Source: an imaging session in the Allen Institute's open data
# A neuron that earns water while its neighbours fall quiet

In this session a mouse controlled a water port with one neuron in its motor cortex, and the neuron was an odd one. Most of its neighbours fired a brief burst once or twice a minute. This one was active almost all the time during the task, and what stood out in its activity were the pauses. When it paused, hundreds of other cells became more likely to fire. Of 534 cells in view, it was one of the few most strongly opposed to that sparsely firing majority.

The port was therefore wired to one end of a seesaw that spanned the whole imaged patch. One position of the seesaw brought water, and the other unlocked the next trial. The mouse never missed, and it spent nearly as much time waiting for the neuron to pause as using it to move the port.

## The circuit and the task

The cells lay 112 micrometres below the surface of primary motor cortex, near the top of layer 2/3, in a male mouse seven and a half months old. In general this layer holds many excitatory pyramidal cells that fire rarely, and a minority of inhibitory interneurons, many of which fire steadily. Here a fluorescent calcium indicator reported activity 58 times a second. Nothing marked cell type.

Each trial began with the port withdrawing out of reach, followed 0.18 seconds later by a tone. Whenever the chosen cell, called the conditioned neuron, was brighter than a threshold, the port stepped closer, faster the brighter the cell. If the port arrived within 10 seconds, a lick released water. After 2 seconds allowed for drinking, the neuron had to dip briefly below threshold to unlock the next trial. There were 106 trials in 25 minutes, with a short rest before and after.

In the published account of this task, an active cell is chosen and the threshold is set at its median resting brightness. Mice typically raise its activity within tens of trials, few other cells change as much, and brief bursts move the port, mostly in the last second before water (Daie and colleagues, 2026, bioRxiv preprint). The experimenter's note on this session reads "dense expression, no learning". Unless another study is named, the numbers below come from this one session, and the mechanisms are interpretations.

## The conditioned neuron stayed high through the task

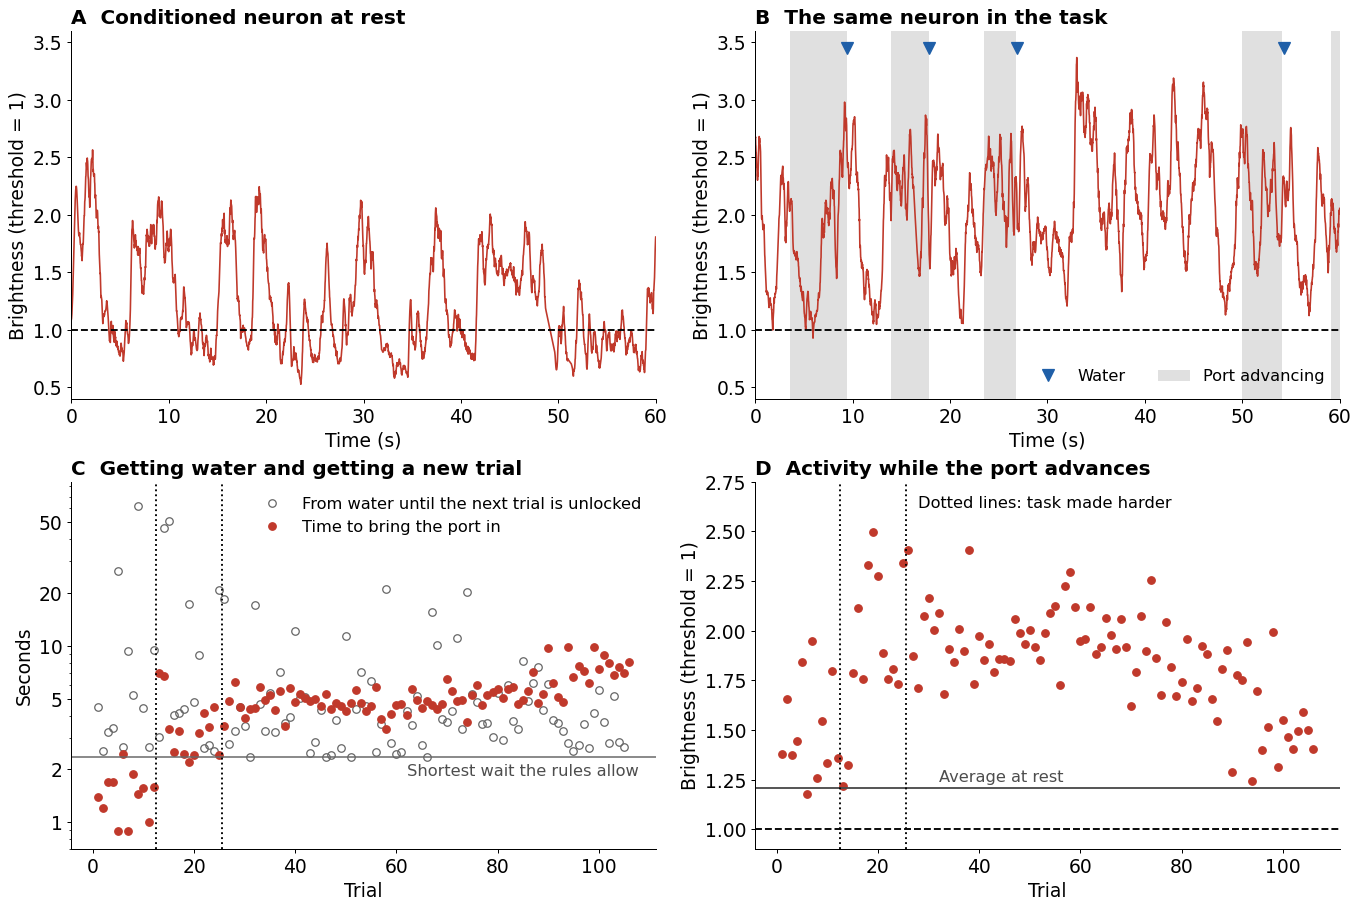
At rest the conditioned neuron already swung between high and low levels every few seconds (panel A). It was above threshold 60% of the time before the task and 62% afterwards, much as a threshold set from rest implies. During the task it was above threshold 92% of the time (panel B), and its mean brightness was 48% higher than in the first rest. A shift of focus early in the task may have inflated that figure, but the neuron was already 25% brighter before the shift. The typical cell monitored alongside it differed by 3% or less between task and rest, although one rose as much as it did. The neuron's high level was broken about eight times a minute by dips lasting roughly 2 seconds.

All 106 trials were rewarded. Bringing the port in took 34% of the session. The waits between water and the required pause took 49%, or 33% beyond the minimum of 2.35 seconds that the rules imposed. The median wait was only 4.0 seconds, but 15 waits exceeded 10 seconds and one lasted 62 (panel C). During long waits the mouse returned to lick the dry port.

Success owed little to timing. At the final difficulty the port arrived in a median of 5.0 seconds. The same neuron's activity, taken from random moments in that part of the task, would have delivered it in 5.3 seconds and met the deadline 97% of the time. Its resting activity would have met that deadline less than a tenth of the time before the task and about a third of the time after. What earned the water was a sustained elevation, probably reflecting the drive that comes with being alert and engaged.

The cell was about four and a half times as bright as the median cell, and its body looked filled where most neighbours looked like rings. Steady firing of this kind suggests an interneuron. That is a guess, since heavy indicator expression can also alter a cell's appearance and signal.

## It stepped up once and later faded

At first the port came so easily that resting activity alone would almost always have delivered it in time. Its gain was then cut twice. From trial 13 the neuron had to supply about four times as much activity as at first, and from trial 26 six to seven times as much. Trials 13 and 14 each took about 7 seconds, up from 1.5. Then the neuron stepped up. While the port advanced, it was 51% brighter in trials 15 to 25 than in trials 10 to 14 (44% in the live signal that drove the port; panel D), and the time to arrival fell to 3.2 seconds. This was the second largest rise among all 534 cells. The median cell changed by −3%, and the focus, judged from the pattern of brightness across cells, barely moved.

That looks like a quick and selective adjustment, and it qualifies the note of "no learning". But the comparison rests on five early trials, the neuron also became 22% brighter between trials, and it had already held a similar level during an earlier long wait. The mouse may simply have begun using a state it already had.

No improvement followed. At fixed difficulty, arrival slowed from 4.9 seconds in trials 26 to 45 to 7.1 seconds in the last twenty, as the neuron dimmed by 22%. A slow drift of focus could account for roughly one to two thirds of that dimming, and waning thirst may account for the rest. With every trial rewarded, there was little pressure to do better.

## The sparse majority fired in its pauses

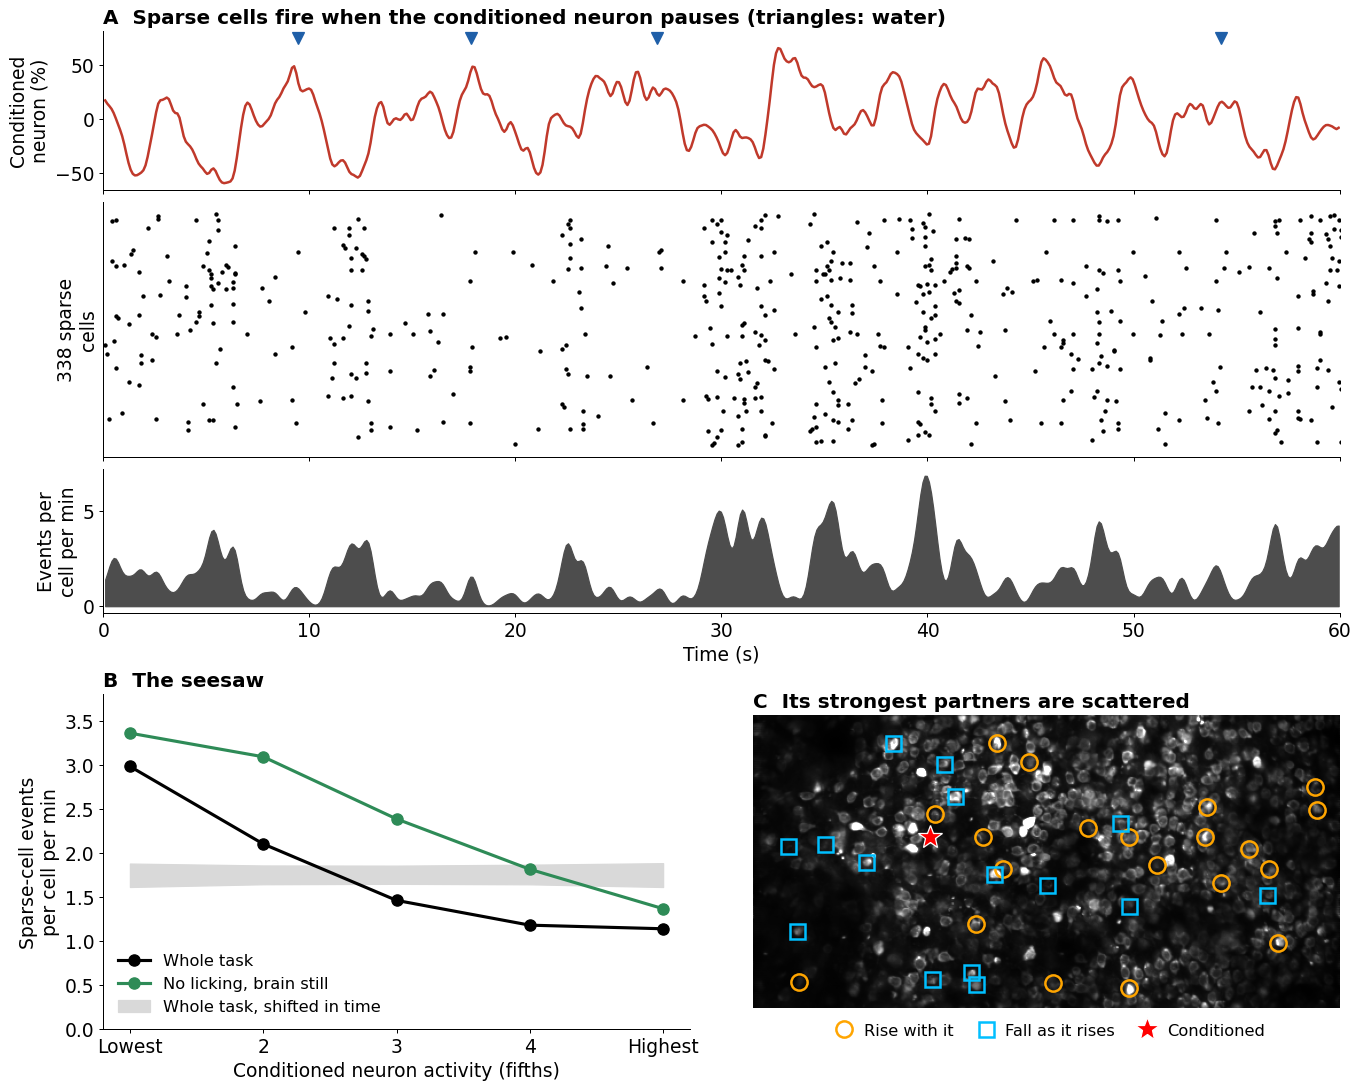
Of the 534 cells, 338 were sparse, meaning that they sat at a flat baseline broken by occasional large calcium events. The boundary is soft, and the remainder included both busy cells and faint, quiet ones. The median sparse cell had 1.4 events a minute. These events gathered into loose volleys, which tended to fall in the conditioned neuron's dips (panel A).

When the neuron was in the lowest fifth of its range, sparse cells produced 3.0 events per cell per minute. In the highest fifth they produced 1.1 (panel B). That is a 2.6-fold difference, where chance alignment gives 0.9 to 1.1. It was widely shared: 309 of the 338 cells, or 91%, fired more when the neuron was in its lower half. The difference was about twofold when every other cell was counted, sparse or not.

Neither licking nor the trial sequence was needed. The difference was 2.5-fold in the 450 seconds with no licking, no trial start and little brain motion. It was 2.1-fold in the still parts of the waits, when the port was parked. It was present before the task began, at 3.5-fold, and more weakly in the final rest, at 1.8-fold. Training in this session therefore did not create it. Nor did it come from background glow or from focus, since cells that brighten and cells that dim with a focus shift showed it alike.

The conditioned neuron's correlation with the sparse cells' combined event rate was −0.47 in still periods, among the most negative of any cell. It is tempting to conclude that it inhibits them. However, three other busy cells opposed them about as strongly. The effect also did not fade consistently with distance: cells about thirty cell widths away were affected much like cells seven widths away. And the two sides changed within about 0.2 seconds of each other, too close for calcium signals to show which led.

A shared change of state is the likelier cause. There is a precedent in whisker motor cortex, where about half of layer 2/3 cells reduce their firing as whisking starts and only 3% increase it (Sreenivasan and colleagues, 2016, Neuron). Here too, small movements or surges of alertness could excite a few steadily active cells while damping the rest. Whisking, limb movement and pupil size were not available, so that explanation remains untested.

## Two small teams and a changing crowd

The conditioned neuron had company. In still periods, 20 cells rose and fell with it, with correlations above 0.25, and 15 moved against it with correlations below −0.25. The pattern of coupling across cells repeated between alternate minutes of the session (correlation 0.82). Both teams were scattered through the field (panel C), and the neuron's allies lay no closer to it than other cells did.

Of these 35 partners, 33 lay outside the sparse group. About three quarters were among the busiest cells in the field, the one in nine that were visibly active more than a tenth of the time. Busy cells reveal correlations more easily, which explains part of that excess. Even so, the busy minority clearly contained two opposed groups, one active with the conditioned neuron and one with the sparse majority. Interneuron classes that inhibit each other, as VIP and somatostatin cells are known to do, could produce this arrangement. So could two sets of excitatory cells with different long-range inputs.

The sparse cells did not form a fixed team. In the 1.5 seconds around each pause that unlocked a trial, only about 7% of them fired, against about 4% in a random stretch of that length. Two such volleys shared almost no pattern (correlation 0.03), and 99% of sparse cells took part at least once. Yet membership was not wholly random. The identities of the active cells distinguished a pause between trials from a pause early in a trial with 77% accuracy on held-out trials, against 50% by chance. The state seems to set how many cells may fire, while other inputs, perhaps about posture or the port's position, bias which ones do.

## The start of a trial tipped the seesaw twice

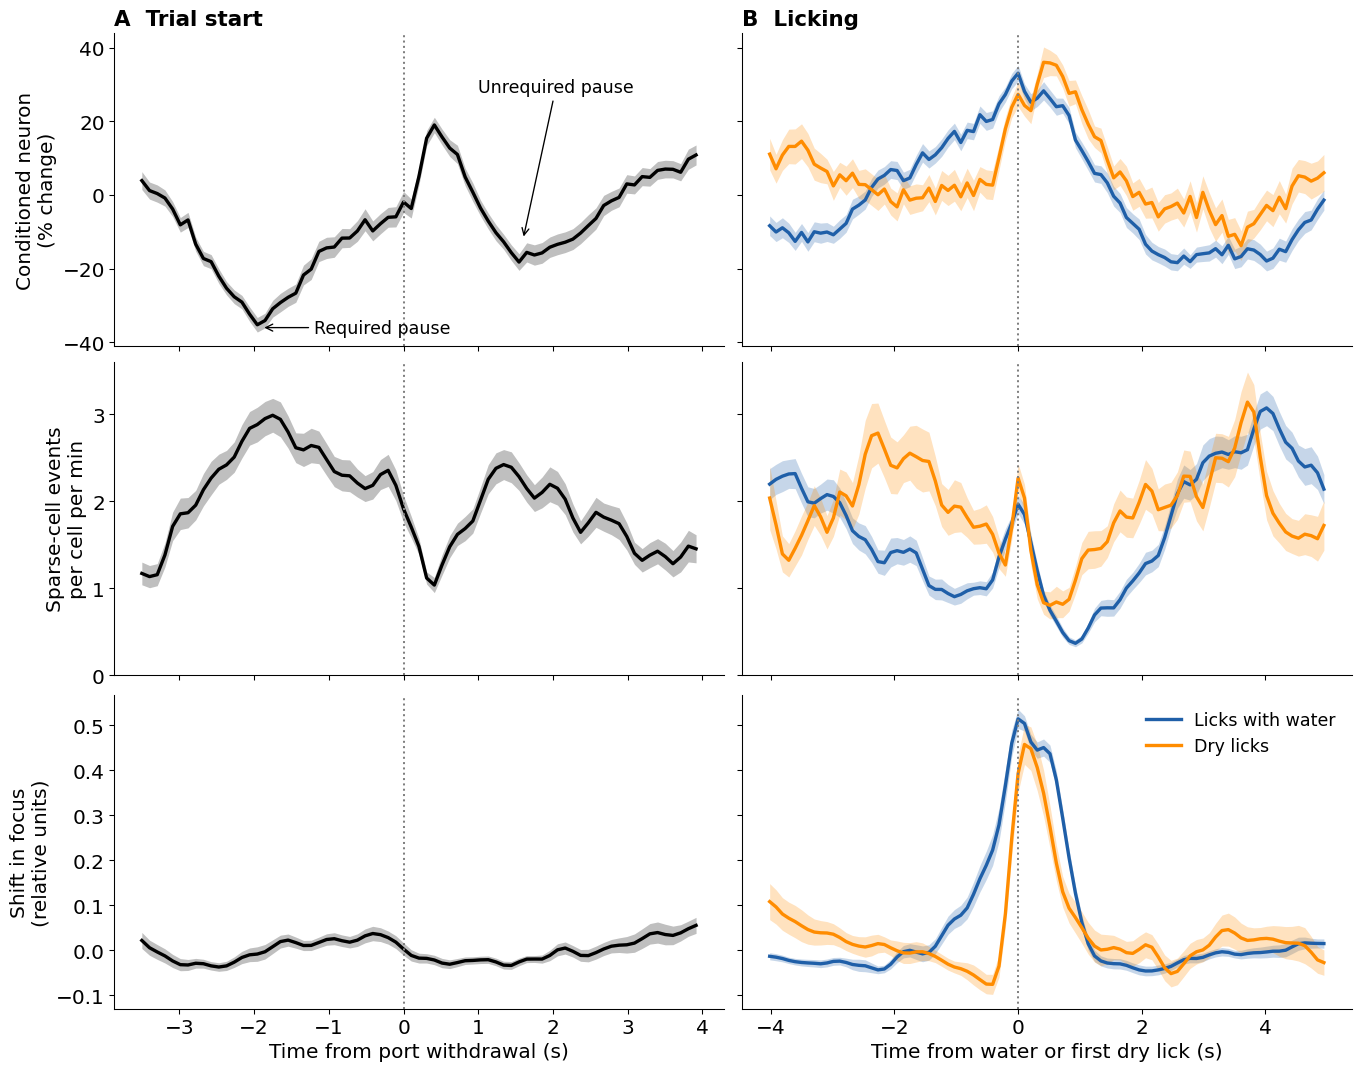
The task's rule guarantees a dip in the conditioned neuron about 2 seconds before each trial (column A). The rule says nothing about the sparse cells, yet they peaked at that moment, at about 2.8 events per cell per minute against a task average of 1.8. Without being designed to, the apparatus tended to start trials just after a volley in the surrounding population.

When the port withdrew and the tone sounded, the conditioned neuron brightened by 24%, getting halfway there about 0.2 seconds after the withdrawal. Sparse firing fell from 2.3 to 1.3 events per minute. Then both reversed. Between 1.2 and 2.2 seconds, the neuron was 25% below that early peak, having fallen in 88 of 97 trials, and 8% below its level just before the withdrawal. Sparse firing recovered to 2.2. The focus was nearly steady throughout.

This second pause worked against the mouse, because it slowed the port while the clock was running. At the final difficulty, the neuron was 29% dimmer in this early window than shortly before water, when the port had almost arrived. The contrast was nearly absent in the first 25 trials, when the port came within a few seconds.

The neuron behaved as though the mouse oriented to the start of the trial, relaxed while the port was far away, and roused again as it approached. In the published apparatus a pole on the port lets the whiskers sense that approach. The loop may thus have partly run itself, with the approaching port exciting the cell that made it approach. But mice that learn the task also move the port late in the trial, and because the cell drives the port, the session cannot establish which came first.

## Water quieted the majority beyond what the seesaw predicts

Sparse firing fell to 1.0 events per minute as the port closed in (column B). It rose briefly at the first lick, when brain motion was greatest, and then reached its lowest point of the trial. At 0.9 seconds after water it was 0.4, about 80% below average. It recovered by 2.5 seconds and overshot to about 3 at 4 seconds.

The long waits supplied a comparison: 40 bouts of licking at the dry port, which moved the brain almost as much. These also quieted the sparse cells, but less deeply and more briefly. Between 1.2 and 2.2 seconds, when the brain had settled, the rate was 1.0 after water and 1.8 after dry licks. The suppression was deeper after water in 15 of the 19 trials that contained both. Dry bouts began from a higher rate, but the gap remained among bouts that began equally quiet. In that window 163 cells (31%) were reliably dimmer than they had been a few seconds before water, and only 30 (6%) were brighter. These changes bore no relation to a cell's sensitivity to focus.

Here the simple seesaw fails. In the same window the conditioned neuron was back at its average level, which in still periods went with about 2.1 events per minute, twice the observed rate. It also rose at least as much for dry licks as for water. Something else must hold the sparse cells down during drinking.

Reward is known to recruit VIP interneurons across the cortex (Szadai and colleagues, 2022, eLife). Those cells are usually thought to release pyramidal cells from inhibition, however, and the net effect here was the opposite. Other inhibitory cells, or a withdrawal of excitation while the mouse holds still and swallows, would fit better. Rewarded bouts also contained slightly more licks, 3.9 against 2.8, so the cause may be the act of drinking rather than its value.

## A few cells marked the events of the trial

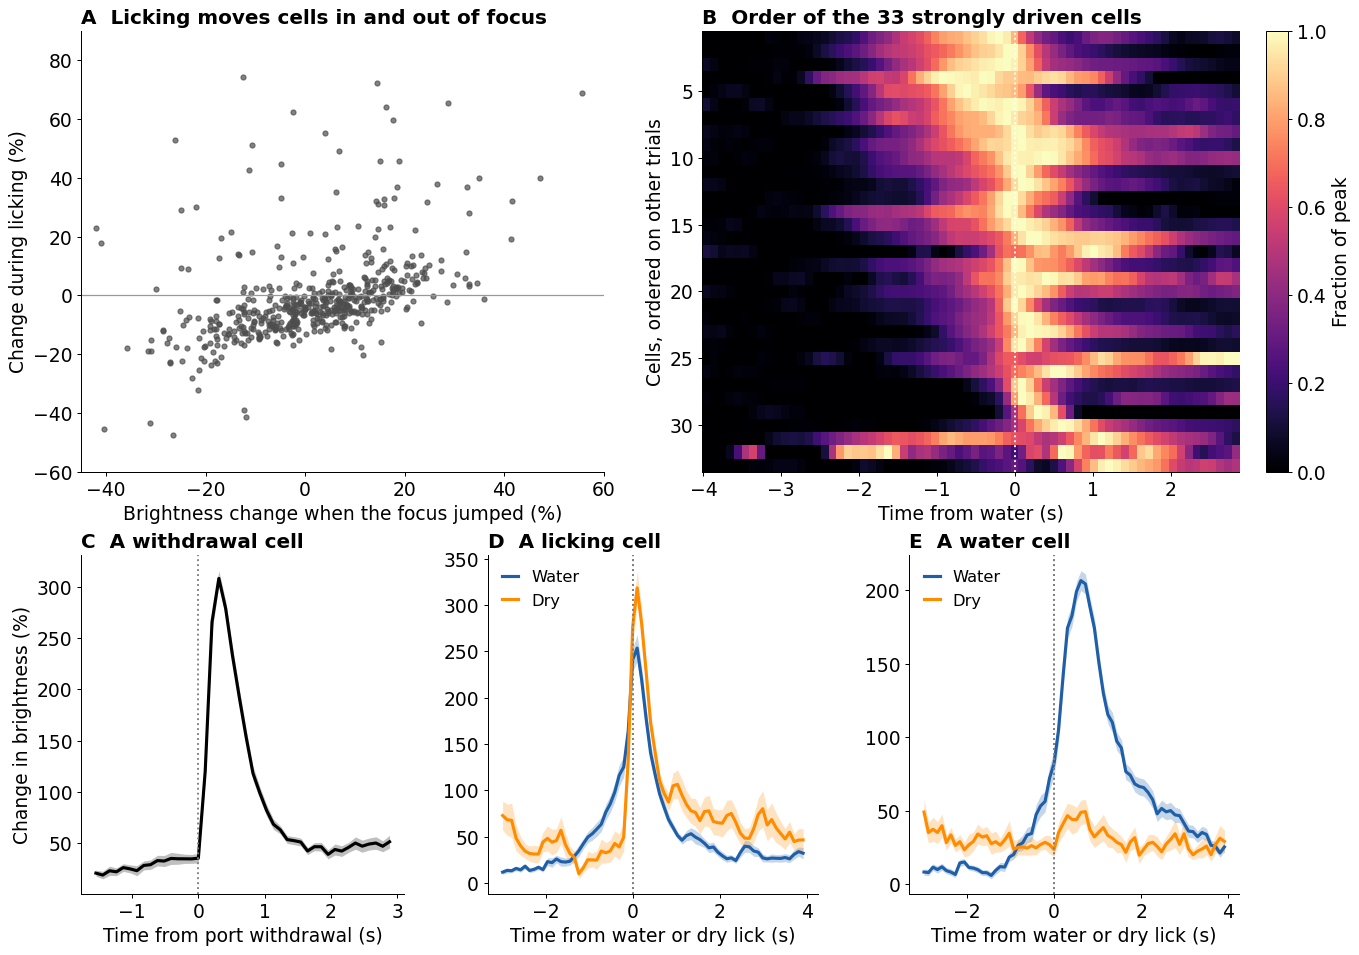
At face value, 306 cells (57%) changed brightness during rewarded licking. Much of this was mechanical. About 92 seconds into the task the focal plane jumped, brightening some cells and dimming others. The same cells brightened and dimmed with each lick bout (rank correlation 0.55; panel A, with eight extreme cells off scale). Licking evidently pushed the brain through the plane of focus. Up to a third of the conditioned neuron's own rise during licking could have arisen this way.

After allowing for focus, 33 cells (6%) still brightened by more than 40% around the time of water. They came on in a repeatable order, from about 2 seconds before water to 0.8 seconds after it (panel B; rank correlation 0.79 between alternate trials). Twenty were halfway to their peak at least half a second before water, and most peaked close to the rewarded lick. The order probably follows the behaviour, from anticipation and reaching with the tongue to contact and swallowing. It need not be a sequence generated within the cortex.

Some individuals were remarkably dependable. One cell more than tripled its brightness when the port withdrew, and it responded on 102 of 105 trials (panel C). It began about 0.1 seconds after the withdrawal, apparently just ahead of the tone, so the port's motion or noise is the likely trigger. Only 12 cells in all were reliably excited at trial start.

Another cell responded to licking whether or not water came (panel D). A third peaked 0.6 seconds after water and responded on 89 of 97 rewarded bouts, but on only 5 of 40 dry ones (panel E). It began to rise slightly before delivery, so it may reflect expectation as well as consumption. Only five cells clearly preferred water to dry licks, and four preferred dry licks. Strong signals about particular events thus belonged to a handful of cells, while the common response was to fall quiet.

## What this session suggests

This patch of upper motor cortex swung every few seconds between two ends of a graded range. At one, a small scattered group of busy cells was active and the majority was subdued. At the other, that group paused, a second small group came on, and a changing few percent of the sparse cells fired. The alternation existed before the task, trial events pushed it back and forth, and drinking added a suppression of its own.

Attaching a reward to one neuron can therefore mean attaching it to a state of the whole local network, and perhaps of the whole animal. That may be one reason this mouse showed so little lasting change, although a task that began easy and never cost it a reward also asked for little. Whether the conditioned neuron helps to impose the quiet, or only reports the state that causes it, could be settled by identifying its type and stimulating it while watching its neighbours.

